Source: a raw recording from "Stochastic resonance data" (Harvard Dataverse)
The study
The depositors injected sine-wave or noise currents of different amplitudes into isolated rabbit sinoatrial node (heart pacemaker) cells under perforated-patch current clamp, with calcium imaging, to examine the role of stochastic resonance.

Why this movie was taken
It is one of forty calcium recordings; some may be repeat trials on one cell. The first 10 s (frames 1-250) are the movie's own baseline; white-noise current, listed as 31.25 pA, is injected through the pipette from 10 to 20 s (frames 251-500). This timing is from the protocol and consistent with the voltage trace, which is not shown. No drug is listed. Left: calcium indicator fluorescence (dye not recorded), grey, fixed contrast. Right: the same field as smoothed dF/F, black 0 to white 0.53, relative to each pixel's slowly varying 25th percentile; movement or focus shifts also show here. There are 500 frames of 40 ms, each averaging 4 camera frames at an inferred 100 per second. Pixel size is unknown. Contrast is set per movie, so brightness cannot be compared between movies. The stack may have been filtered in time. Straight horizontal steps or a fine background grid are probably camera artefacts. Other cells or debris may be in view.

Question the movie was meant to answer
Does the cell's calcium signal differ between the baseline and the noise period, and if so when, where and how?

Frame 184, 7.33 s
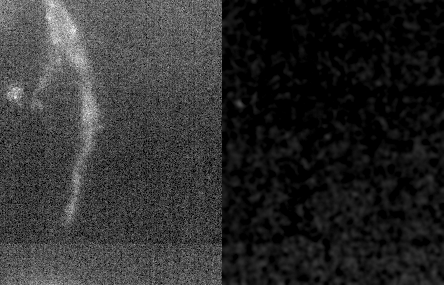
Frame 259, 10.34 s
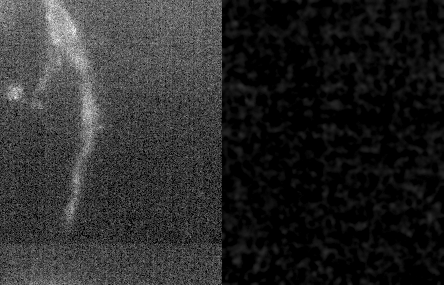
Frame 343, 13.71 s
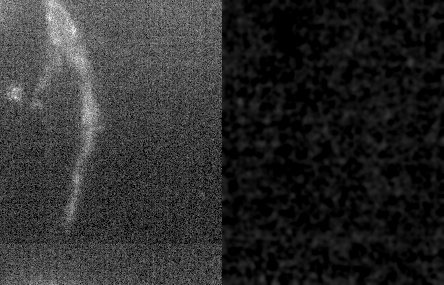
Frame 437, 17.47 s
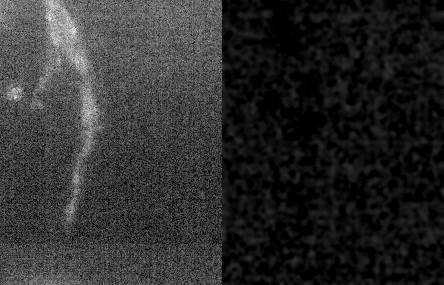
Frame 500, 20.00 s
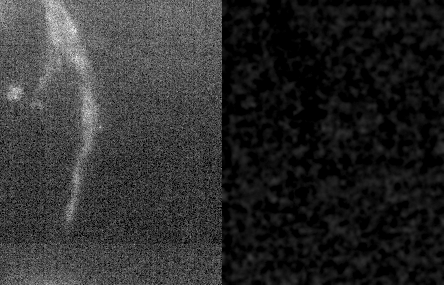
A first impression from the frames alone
On-schedule local releases fail to start a beat only under noise. Seen: broad-end releases at 11.30-11.46 s and 17.60-17.80 s rise to about 0.15-0.2 dF/F and fade. Whole-cell transients follow only at 11.69 and 17.93 s, giving intervals of 0.76 and 0.83 s. A weaker release at 13.75 s takes about 0.19 s to be followed by a beat, against 0.05-0.11 s in baseline. The releases come about 0.37-0.50 s after the previous beat, within the baseline delay. None of 20 baseline beats was preceded by a failed release. Established: local release drives inward sodium-calcium exchange current that normally helps bring the membrane to threshold. Inference: the injected current may have been outward at those moments, so noise can veto a local release as well as assist one. In a cell that already paces itself, noise would then disrupt rhythm rather than help it. Two failures in 17 cycles could be chance.

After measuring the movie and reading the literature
Local calcium releases without a prompt heartbeat
In one heart pacemaker cell, small calcium releases at one end ran straight into a beat while the cell was left alone, but two died out unanswered and a third was answered late during injected electrical noise; a second cell shows unanswered releases without any noise, so noise is not required.

The deciding test cannot be run: neither voltage nor injected current is available, and there is no sham repeat. What follows separates what is seen from what is guessed.

A pacemaker cell normally beats when membrane currents and small local calcium releases reach threshold together. In recording 597 at rest, calcium rises first at the broad end and the whole cell flashes 14-71 ms later. No baseline cycle contains a clear release that dies alone (0 of 20-21; one tiny one-frame blip of 0.035 at 8.90 s).

During noise, two do. At 11.30-11.42 s a wave fills the broad end, reaches the junction and stops. At 17.60-17.80 s another enters the upper shaft and fades. A third, weaker, at 13.8 s is answered late. The two clear events stand about 10-15 SD above quiet noise in the raw top and broad regions, without movement or background change. They start on schedule and are as large as releases that lead beats at rest. The first reader's observation holds.

A broader change was not described: most later beats have no leading release (18 of 21 baseline beats had one; 3 of 15 after 11.2 s). This survives on raw fluorescence at four thresholds, so dF/F normalisation did not make it; 40 ms averaging limits single lead values but not the group shift. It starts about 1 s after the nominal noise onset, which speaks against an immediate noise effect.

The best account, at about even odds, is that noise shifts the membrane relative to threshold, so releases and beats come apart in this cell. Outward current vetoing a release is possible, but untested.

Evidence against noise as the cause is substantial. Failures per beat could be chance (p=0.22 for two, 0.098 for three). Recording 605 shows 2-3 unanswered releases in baseline and 1-3 under noise (images); 577 shows them after noise is switched off; 637 shows no clear one. The noise-only pattern recurs in 0 of 3 comparable recordings, and the lost lead in 0 of 2. The intervals with failures are the longest three, but long intervals also expose releases.

The source paper reports slowing by low-amplitude noise in some cells, and irregularity of fast cells; the passages read do not describe single releases failing in a firing cell. The nearest paper opened, PMC9730041, already shows a failed attempt after local release under adenosine, and PMC8063038 shows missed ignitions in waking cells. What remains is a known kind of event in a new setting, in one cell, worth checking against the deposited voltage.

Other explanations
1) Intrinsic stochastic failure of release-to-beat coupling, unrelated to noise, or a spontaneous change of state of this cell. For: baseline failures in 605, post-noise ones in 577; chance p=0.22/0.098; no change in the first ~1 s of noise. Against: none in this cell's baseline, and simultaneous loss of leads. About 0.3.
2) Reverse causality: a subthreshold noise depolarisation evoked the release as an abortive beat. For: one-frame distal rise at 17.68 s (0.035); source paper reports noise-enlarged subthreshold Ca-Vm events in dormant cells. Against: no distal rise at 11.34 s; events spread as waves from the broad end. About 0.15.
3) Releases are passengers: membrane currents set the beat and a late beat merely exposes a release. Not excluded, and not separable from the best explanation without voltage.
4) Lower calcium load under noise. For: fewer leads, slightly smaller shaft peaks. Against: failed releases are full size. Below 0.1.
5) Artefact of motion, normalisation, illumination or averaging: below 0.02.

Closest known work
Nearest: PMC9730041 (opened at passages), adenosine in rabbit sinoatrial cells. Figure 7D shows local-release growth that failed to generate an AP, a 'failed AP attempt', called clock uncoupling. Same: local releases in a rabbit pacemaker cell without a beat. Differs: adenosine and weaker releases there; here normal-sized releases during injected current. What is left as new is only this setting plus the lost lead, in one cell.
PMC8063038 (opened at passages): guinea-pig dormant cells woken by cAMP; missed ignitions follow failed escalation of releases (Figure 4C). Differs in species, state, cause.
PMC13174630 (opened), source: noise slowing and dysrhythmia, without release-level failure in a firing cell.
PMC3695077 (abstract; passages): release timing co-varies with cycle length.
PMC4337365 (passages): review of dysrhythmia from poor clock coupling.
PMC3403383, PMC4991839 (abstracts only): inverse stochastic resonance in neurons.

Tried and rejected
Motion, splice and background artefact: rejected. Lead loss produced by the dF/F baseline or smoothing: rejected by repeating it on raw fluorescence. Frame averaging: each frame averages 4 camera frames over 40 ms, so leads are interpolated within about one frame and single values are rough, but it cannot create 3-5 frame events or a selective 30 ms group shift. Possible temporal filtering by the depositors is unknown but would act on both periods. The broad end runs to the frame edge, so origins outside the field are unseen. Failed releases being weak or mistimed: rejected. Noise-specificity across cells: failed (605 baseline failures). Lead loss as a general effect: failed in 605 and 637. Gradual run-down: no trend within periods (p=0.67, 0.74); a spontaneous step cannot be excluded. Correction to the earlier draft: 577 has one near-full event at 19.88 s, inside the noise period. Searches found no paper on release failure under injected noise in a firing cell; this was a limited search.

